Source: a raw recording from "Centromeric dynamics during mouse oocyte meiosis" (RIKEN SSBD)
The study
Confocal time-lapses of mouse oocytes in meiosis, covering SUMO, PIAS ligases, Sgo2 and PP2A at centromeres, and centromeric cohesion.

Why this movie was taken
It is one of several recordings of oocytes expressing tagged SUMO1, SUMO2 or SUMO3 in the conjugatable (gg) form, apparently to compare where each goes during meiosis. Here it is SUMO1, going by the folder name; "NG" in the file name may be the green tag, but this is not explained. No drug or other treatment is stated. Left panel: fluorescence, a maximum projection of 10 planes 2.7 µm apart; green is tagged SUMO1, magenta is not named but is probably H2B-mCherry (chromosomes). Right panel: transmitted light, middle plane only. The field is 30 µm, 0.085 µm per pixel. There are 61 frames about 10 min apart, 0 to 601.1 min; 28 are missing and black. The stage at the start is not recorded. Whole-field jumps are probably microscope re-centring. Images are smoothed, gamma 0.8, with fixed contrast per channel, so a weak channel may show mostly background; bleaching is uncorrected. Projection hides depth.

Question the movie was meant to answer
Where is tagged SUMO1 relative to the chromosomes, and does this change over time?

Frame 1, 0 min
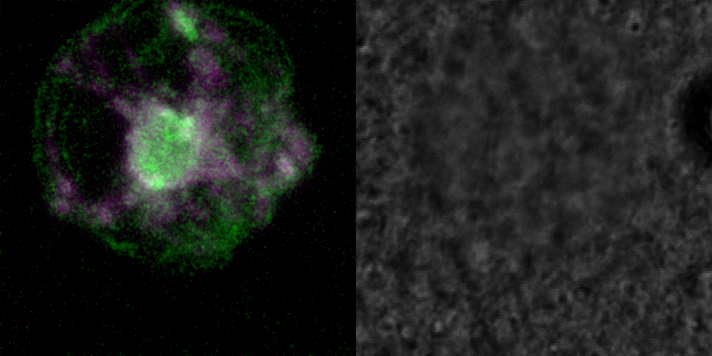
A fully grown mouse oocyte waits in prophase I with its chromosomes inside a large nucleus, the germinal vesicle. When CDK1 activates, the envelope breaks down, chromosomes condense, a spindle forms, and homologues separate in anaphase I; centromeric cohesin, protected by Sgo2-PP2A, holds sister chromatids together until meiosis II. SUMO is conjugated to target proteins by E1, E2 and E3 enzymes (including PIAS ligases) and removed by SENP proteases. Conjugatable SUMO1 therefore reports modified proteins plus a free pool, and the movie asks whether it is found on chromosomes or centromeres as meiosis proceeds.

Here the oocyte still appears to be in prophase I. Tagged SUMO1 fills a roughly 23 µm domain with a thin rim, the size of a germinal vesicle, and transmitted light shows smoother material there than in the granular cytoplasm. The rim fits SUMO1-modified RanGAP1 at nuclear pores, known from other cells. Chromatin (probable H2B) is diffuse, with strands reaching the periphery and a cloud around a 6 µm body, probably the nucleolus. SUMO1 is strongest over this body, with brighter caps at its edge that may be perinucleolar heterochromatin, where centromeres often cluster. Projection cannot separate SUMO1 inside the nucleolus from a shell around it.

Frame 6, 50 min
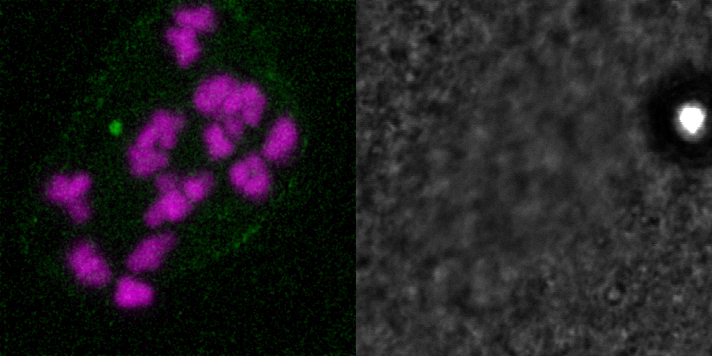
The oocyte has left prophase arrest: by 30 min its diffuse chromatin has condensed into thick chromosomes, and the nucleolar SUMO1 domain is gone. Together with the collapse of nuclear SUMO1, this fits germinal vesicle breakdown under CDK1, with the nuclear pool diluting into the cytoplasm and probably some deconjugation by SENPs. The mixing is gradual: at 30 min SUMO1 haze still fills a sharp-edged domain about 19 by 21 µm, and by 50 min the contrast with the cytoplasm has fallen to about a third. A faint SUMO1 boundary persists, perhaps an envelope remnant, and has widened to about 23 µm. The missing frames hide the moment of rupture.

From 30 to 50 min the chromosomes become stubbier and move apart with this boundary, some taking the lobed or ring-like shapes of bivalents. Early microtubule pushing could drive this, but microtubules are unlabelled.

SUMO1 stands out mainly in one shrinking off-chromosome body 1-2 µm wide, possibly a nucleolar remnant or SUMO-rich nuclear body. At 30 min the condensed chromosomes also carry slightly more SUMO1 than the nucleoplasm between them. By 50 min they do not, so a last chromatin-bound pool has probably been released. No centromeric foci are evident.

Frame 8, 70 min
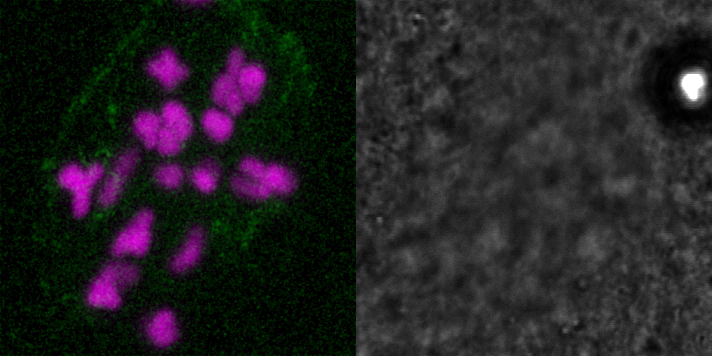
The oocyte is in early prometaphase I, with condensed bivalents still scattered and no metaphase plate. Between 50 and 70 min they become more compact and separated, and clumps in the middle resolve into single lobed or rounded bodies. Continued condensation and microtubule pushing probably both contribute, though rotation in depth can also change projected shapes.

The off-chromosome SUMO1 body is dissolving: it is smaller at 60 min and only a faint speck at 70 min. SENP deconjugation or dispersal of its proteins could explain this, but it may also be leaving the imaged planes.

SUMO1 still outlines the former nucleus and is now a thin line on one side and patchy on the other. This favours envelope remnants over a simple organelle boundary, perhaps carrying SUMO1-RanGAP1 on leftover pore material. At 70 min faint SUMO1 streaks also overlie a dim elongated bivalent near the edge of the group. They could lie on the chromosome or on membrane above or below it. The other bivalents show no distinct SUMO1 foci, so there is still no clear centromeric pattern.

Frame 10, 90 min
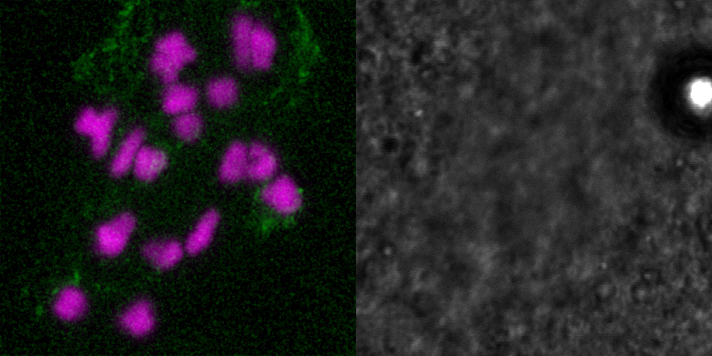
The oocyte remains in early prometaphase I: its bivalents are more compact and better separated, but still scattered with no plate. Two central bivalents seem to have moved away, leaving a chromosome-poor middle between the upper and lower groups. Microtubules growing from the centre could be pushing them outward, as known from other mouse oocytes, but the spindle is unlabelled and projection could create a similar gap.

The envelope remnants are breaking up unevenly. SUMO1 still traces a thin arc about 7 µm long beside the upper bivalents, but elsewhere the boundary has given way to broader patches, smaller pieces beside a few outer bivalents, and a faint strand running into the chromosome-poor middle.

The SUMO1 streaks over the elongated bivalent are gone, if it is the same one, which favours passing membrane over a stable chromosomal site. A faint SUMO1 haze now overlies one side of its rounded neighbour and a bivalent across the group. This could be early SUMO1 on chromatin or more overlying membrane; most bivalents lack it, so no general centromeric pattern is established.

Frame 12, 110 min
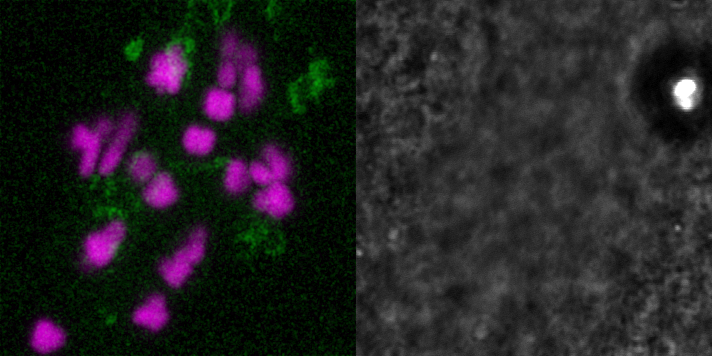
The oocyte is still in early prometaphase I, and the clearest change is that SUMO1-bearing envelope remnants are folding up into clumps. At 100 min one remnant beside the upper bivalents is still a thin line about 8 µm long; by 110 min a crumpled patch lies in that area. Loss of lamina support and microtubule pulling could both collapse membrane sheets this way, though neither is labelled.

Bivalents shift by a few micrometres without forming a plate. One rounded bivalent now lies nearer the middle, so steady outward pushing is not clearly supported.

SUMO1 over the uppermost bivalent joins a curl beyond its edge, favouring overlying or attached membrane. Haze persists over the rounded left-central bivalents, where it is continuous with a looser mesh extending past them, so membrane lying over them is likelier than chromatin SUMO1. A faint SUMO1 strand still crosses the chromosome-poor middle from this mesh, and so is more likely drawn-out membrane than early spindle-associated SUMO1. No discrete centromeric pairs are evident.

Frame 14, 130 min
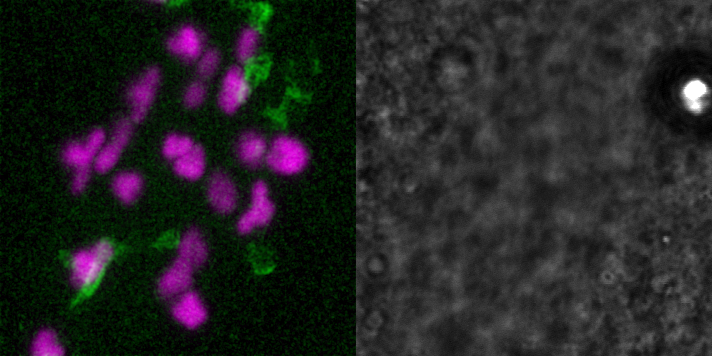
The oocyte remains in early prometaphase I, and its probable envelope remnants are being gathered into tighter, brighter SUMO1 structures. The loose patch beside the lower-left bivalent, still crumpled at 120 min, is replaced at 130 min by a sharp streak about 6 µm long lying along that bivalent. It runs past the chromosome's edge and joins a faint strand toward the middle, which favours membrane folded against or caught on the chromosome over a centromeric site. Microtubules may be drawing it out, though a SUMO1-coated fibre bundle is also possible.

SUMO1 haze peaks over the left-central rounded bivalent at 120 min and is absent from the nearest matching one at 130 min, while another across the group now carries a faint patch. This weakens the case for persistent chromatin SUMO1.

The bivalents keep rearranging without a plate. A two-lobed body, either one bivalent or two abutting, now lies near the centre, so outward pushing, if present, has not cleared the middle. No paired centromeric SUMO1 foci are visible.

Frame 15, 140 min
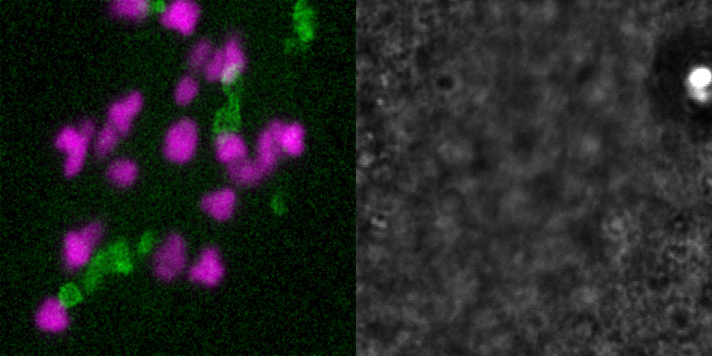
The oocyte remains in early prometaphase I, and the SUMO1 structure on the lower-left bivalent appears to have come away from it. The sharp streak along it is gone, and SUMO1 now forms a broad patch beside the largely bare chromosome. If this is the same material, it has unfolded or turned face-on within 10 minutes, as a membrane sheet could. This argues against a stable centromeric site and makes a taut fibre bundle less likely.

Farther out, SUMO1 outlines a hollow ring nearly 2 µm wide against the outermost bivalent, and a mesh spans two bivalents in the upper group. These shapes fit curled or vesiculating envelope remnants, probably moved by unlabelled microtubules.

Beyond a roughly 1 µm shift of the whole field, several bivalents rearrange without forming a plate, and the central body now appears as a single oval. SUMO1 overlaps chromatin mainly where remnants touch it; no paired centromeric foci appear.

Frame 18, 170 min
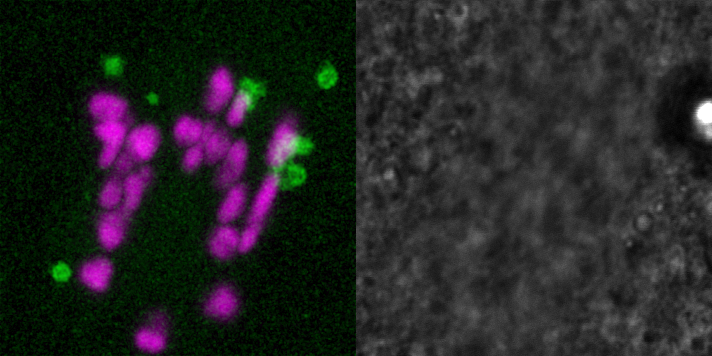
The oocyte has moved further into prometaphase I, and its bivalents now border a chromosome-free space roughly 6 µm across, open at the lower end. In mouse oocytes, bivalents gather on the surface of the early spindle toward its future equator, forming a "prometaphase belt" (PMC12457643). A spindle probably fills this space: diffuse SUMO1 here and around the bivalents is about 1.6 times that in the outer cytoplasm, and transmitted light looks smoother. SUMO1 could be binding the spindle, or a free pool could fill an organelle-poor volume inherited from the nucleus. Projection can still mimic a ring. Many bivalents are now narrower and share a tilt, and one looks like a thin rod 6 to 7 µm long. Kinetochore pulling could stretch and align them, but this may be two bivalents end to end.

The sheets and meshes of SUMO1 have given way to compact bodies 1 to 2 µm wide, some hollow, and a larger cluster, nearly all at or outside the bivalent ring. This fits envelope remnants vesiculating and being swept outward. Bright SUMO1 overlaps chromatin only where clusters abut upper and right-hand bivalents; there is no centromeric pattern. The missing frames hide the order of these changes.

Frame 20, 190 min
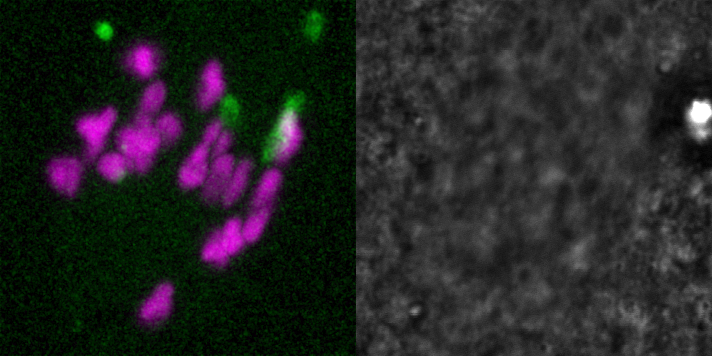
The oocyte is still in prometaphase I, but its bivalents are leaving the open ring for a broad oblique band. The left-hand column breaks up by 180 min and its bivalents gather higher up, while one of the two lowest bivalents joins the right-hand group. By 190 min one bivalent still lies well below the rest. Many right-hand bivalents keep their elongated shape and shared tilt, roughly across the band. This would fit early congression, with kinetochore microtubules stretching homologues along a spindle axis, but the spindle is unlabelled and rotation in depth could contribute.

The separate SUMO1 clusters beside the right-hand bivalent become one strip about 6 µm long, and by 190 min it overlaps that chromosome. Its change in place and width again fits membrane pressed against chromatin. Two smaller SUMO1 bodies disappear, through dispersal, merging or leaving the imaged planes.

Faint SUMO1 specks now overlie left-central bivalents, one at 180 min and two at 190 min. They could be early chromosomal foci or small remnants; most bivalents show none.

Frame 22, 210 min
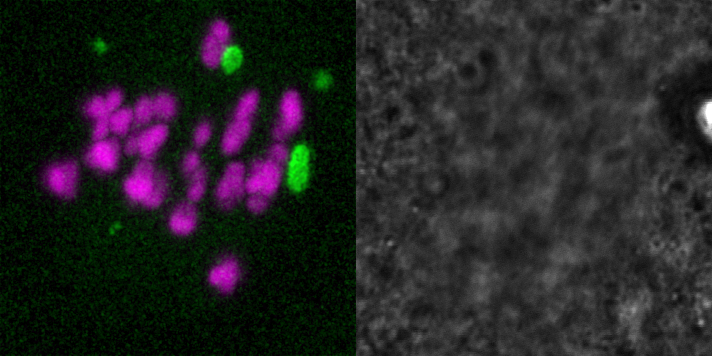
The oocyte is progressing through prometaphase I, its bivalents drawing into a broader, straighter band as the lower right-hand group moves up beside the others. Several bivalents, mostly on the right, lie tilted across the band, and one waisted rod is nearly 6 µm long. This strengthens the case for bipolar kinetochore pulling stretching homologues along an unlabelled spindle axis. The left-hand bivalents remain rounded and clustered, perhaps less stretched or seen end-on, and outliers above and below show that alignment is incomplete.

SUMO1 is now almost entirely off the chromatin. If it is the same material, the strip over the right-hand bivalent has become a bright, smooth oval about 2 by 4 µm beside the band, while another body brightens against the upper outlier. These probable envelope remnants may be compacting, although filled ovals also allow a SUMO-rich condensate. The left-central specks no longer overlie chromosomes, weakening the idea of early chromosomal foci; a faint pair now lies just below that group.

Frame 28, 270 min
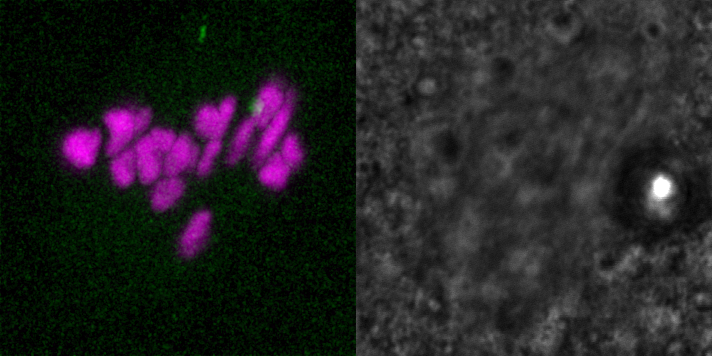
The oocyte is in late prometaphase I, and its bivalents are drawing together toward a metaphase plate. The upper outlier joins the right-hand group by 230-240 min, and the lower one probably does too. At 250 min the bivalents still border an open space on the right, but by 270 min they form a band about 22 by 11 µm, with one bivalent just below it. That straggler may be a different one from the earlier outlier. Diffuse SUMO1 marks an oblique zone about 26 by 15 µm that runs across the band, parallel to the tilt of most elongated bivalents and to faint striations in transmitted light. This is probably the spindle, so sister kinetochore pairs are probably being pulled toward opposite poles along it; whether SUMO1 binds the spindle or fills its organelle-poor volume is unclear.

The large SUMO1 oval rounds into a sphere about 2.7 µm across by 230 min, with a brighter rim than centre, then shrinks and overlaps a lower right bivalent by 250 min. The bright rim favours a sealed vesicle, or another body coated with SUMO1, over an evenly filled condensate. By 270 min only a thin strand above the band and a weak patch over an upper right bivalent remain, through dissolution, deconjugation or departure from the imaged planes. No repeated centromeric SUMO1 pattern appears.

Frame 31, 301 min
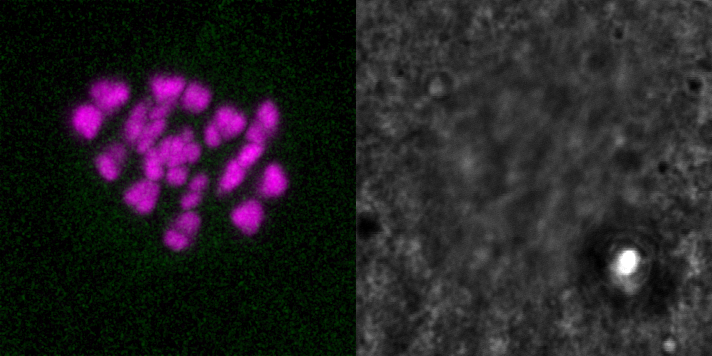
The oocyte is still in late prometaphase I or unstable early metaphase I, and its spindle is probably tilting toward the viewer. At 281 min most bivalents still form an oblique band, many elongated with a shared tilt. By 301 min they occupy a broad, roughly oval array about 19 by 13 µm, several looking rounded and separate. Over the same interval the diffuse SUMO1 zone around them shortens from about 25 to 21 µm and becomes rounder, as an elongated spindle would when foreshortened. This makes a turned plate likelier than bivalents scattering back off it, although some oscillation is possible.

Some right-hand and lower bivalents remain elongated and waisted, parallel to clearer striations in transmitted light. This supports homologues under tension along a spindle still partly in the image plane. No two departing chromosome sets appear, so this is not anaphase.

The SUMO1 strand is gone by 281 min, and the upper-right patch shrinks to a speck, then vanishes by 301 min. These remnants have dispersed, been deconjugated or left the imaged planes. Even the better-separated bivalents show no distinct centromeric SUMO1, although weak signal could be missed.

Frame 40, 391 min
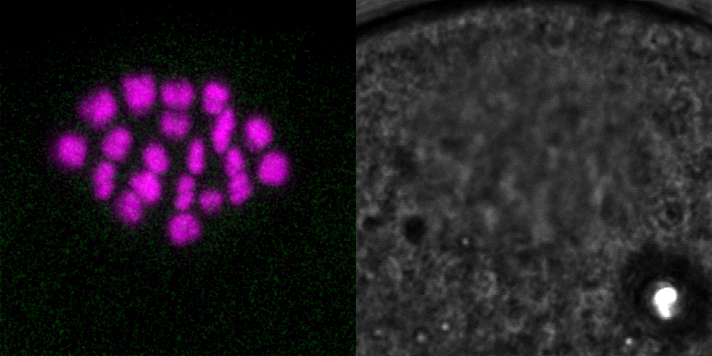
The oocyte remains in meiosis I, and its spindle is probably migrating toward the cell surface. The cortex enters view by 321 min and lies about 6 µm from the nearest bivalents by 391 min. The group also moves from roughly 12 to 17 µm away from a bright cytoplasmic inclusion, which makes simple microscope re-centring insufficient, although the inclusion may move too. In mouse oocytes actin drives this migration to prepare a small polar body (PMC6959240).

The crowded central bivalents separate into about 20 bodies, matching the mouse's 20 bivalents, so homologues have probably not disjoined. The array spans about 19 by 14 µm, as expected for a tilted plate seen partly face-on. Waisted bivalents that were oblique at 321-341 min point more toward the cortex by 391 min, probably because the spindle has turned.

SUMO1 shows no centromeric foci, even on isolated bivalents. Its remaining haze is not an even cytoplasmic pool: it forms a nearly round zone about 18 by 17 µm around the bivalents, almost three times the surrounding cytoplasm. This fits the spindle region seen nearly end-on, whether SUMO1 binds the spindle or fills an organelle-poor space. Overall the haze has dimmed since 301 min, by loss, bleaching or depth.

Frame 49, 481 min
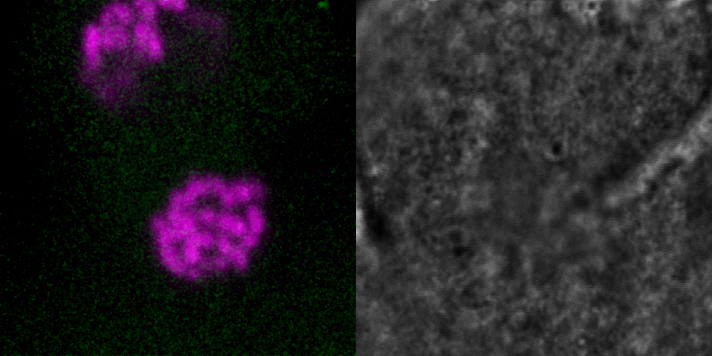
The oocyte has gone through anaphase I and is dividing. Until 421 min about 20 bivalents persist, the waisted ones sharing an oblique tilt as if still under tension, and the group moves little relative to the inclusion. By 481 min chromatin forms two compact sets about 17 µm or more apart. The onset lies in missing frames, but it presumably follows APC/C activation and separase cleavage of cohesin along the arms, while Sgo2-PP2A spares centromeric cohesin.

The complete set is a mesh about 9.5 µm wide, its chromosomes crowded together and seen nearly end-on; the other extends out of the field and focus. Transmitted light shows indentations on both sides, probably the cytokinetic furrow, with smoother material between that fits the central spindle. Which set enters the polar body is unclear after the field jump.

Tagged SUMO1 shows no chromosomal or centromeric foci on the set in view. Its haze fills the cytoplasm between the sets, but no distinct midzone band stands out.

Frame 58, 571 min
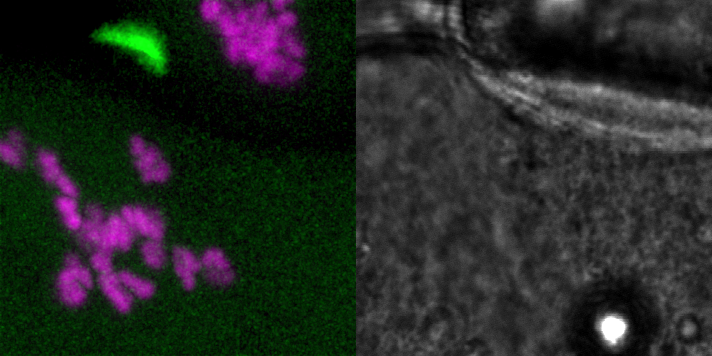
The oocyte has completed cytokinesis and gone straight on into meiosis II. By 501 min a polar body sits beyond a clear cell boundary, while the oocyte's chromosomes are still one compact bar. That bar carries diffuse SUMO1 at about twice the level beside it, following the chromatin closely. SUMO1 may be joining compacted late-anaphase or telophase chromatin. By 571 min this enrichment is nearly gone and the chromosomes have spread over at least 20 µm, several of them V-shaped or two-lobed. This fits sister chromatids still joined at their centromeres, as Sgo2-PP2A protection predicts, in prometaphase II before a new plate forms. The polar body's chromatin is still clumped.

SUMO1 now concentrates most strongly at the division site. At 501 min it forms an arc about 5 µm wide, arching toward the polar body, with a bright spot nearby; at 571 min a brighter crescent lies in the gap beside the polar body. This is probably midbody material: in mouse oocytes the midbody forms a cap bulging toward the polar body and leaves a remnant between the cells (PMC10654508). Which proteins are modified is unknown. By 571 min the oocyte's SUMO1 haze exceeds the polar body's. It is several times brighter than before anaphase, through new SUMO1 or a change in depth. Even isolated chromosomes show no centromeric foci.

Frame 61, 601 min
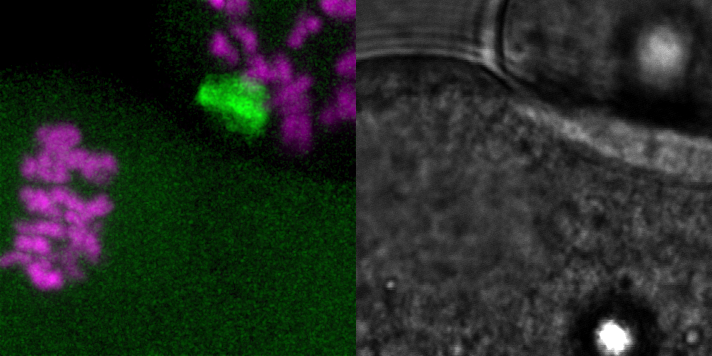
The oocyte is congressing its chromosomes toward metaphase II. They draw in from a scatter of at least 20 µm into a looser cluster by 581 min, a column by 591 min and a plate about 8 by 14 µm by 601 min. Many two-lobed chromosomes lie across the plate, as expected if sister kinetochores are biorienting on a spindle roughly parallel to the nearby cortex. Diffuse SUMO1 is modestly raised in a smooth area around the plate, probably the spindle region. The plate is still ragged, so alignment is probably incomplete.

The polar body's chromatin also resolves from a clump into separate chromosomes, but no plate forms there.

The SUMO1 crescent shifts nearly 10 µm together with the polar body and enlarges from about 11 to 16 µm², becoming a broad patch. The midbody cap of other mouse oocytes resolves by late telophase, leaving a remnant held between egg and polar body (PMC10654508). A remnant tethered to the polar body and turning face-on fits better than a persisting cap, though it may also be loosening. It now overlaps a chromosome edge there, probably by projection. Even as the plate forms, the oocyte's chromosomes show no centromeric SUMO1 foci.

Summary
A mouse oocyte matures by dismantling its nucleus, separating homologues on a spindle, then realigning sister chromatids, still joined, for meiosis II. SUMO1 can be attached to and removed from proteins throughout. At 0 min SUMO1 filled the germinal vesicle, strongest at the probable nucleolus. By 30 min the chromatin had condensed and this pool had collapsed, fitting envelope breakdown. From 50 to 190 min scattered bivalents shifted, bordered an open space near 170 min and entered a loose band, while SUMO1 marked probable envelope remnants that folded, then compacted into bodies, some hollow. These were gone from view by 301 min. Diffuse SUMO1 meanwhile marked the spindle region, elongated until about 281 min and rounder from 301 min as the spindle probably tilted. About 20 bivalents stayed paired until 421 min, probably on a spindle nearing the cortex. Anaphase I began in missing frames; two chromatin sets were present by 481 min and a polar body by 501 min. The oocyte's chromosomes scattered by 571 min and formed a ragged plate by 601 min, while SUMO1 concentrated at the division site and stayed with the polar body.

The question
The movie answers this partly. SUMO1's location clearly changes: it overlaps chromatin around the probable nucleolus at 0 min, lies mostly in remnant-like bodies beside the bivalents at 110 and 190 min, is a haze around the bivalents in the spindle region at 301-421 min, briefly coats the compact chromosome bar at 501 min, and concentrates at the division site from 501 to 601 min. Bright overlap with prometaphase bivalents was patchy and usually continued beyond their edges, so passing material is likelier there than a chromosomal site. No repeated centromeric foci appeared, even on well-separated bivalents (391 min) or meiosis II chromosomes (571 and 601 min). This agrees with reports placing SUMO1 on spindles and SUMO2/3 more at centromeres (PMC4616058). Weak centromeric SUMO1 remains possible, because no centromere marker is present, projection hides depth, and missing frames hide nuclear breakdown and anaphase onset.

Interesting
1. Probable envelope remnants kept SUMO1 for hours, and one body rounded into a bright-rimmed sphere by about 230 min before shrinking. Hollow bodies also formed in other SUMO1 oocytes, which favours vesicles, perhaps carrying pore-derived SUMO1-RanGAP1. I am moderately confident about remnants, less so about their cargo. RanGAP1, nucleoporin and membrane labels, plus photobleaching, would test it.

2. Diffuse SUMO1 on the oocyte's chromosome bar at 501 min was about twice its surroundings and nearly gone by 571 min. A similar pulse followed anaphase in two other SUMO1 oocytes, weakly in one. It may mark sumoylation as CDK1 activity falls between divisions. I am fairly confident of the enrichment, not its cause. A conjugation-deficient SUMO1 and finer time steps would test it.

3. The SUMO1 crescent moved with the polar body and broadened by 601 min. It is probably midbody material: a cap at first, then a remnant between the cells. The cap is known to help retain new proteins in the egg (PMC10654508); whether SUMO1 contributes is unknown. I am confident about the enrichment, less so about its identity. Midbody markers and SENP or E1 perturbation would test it.

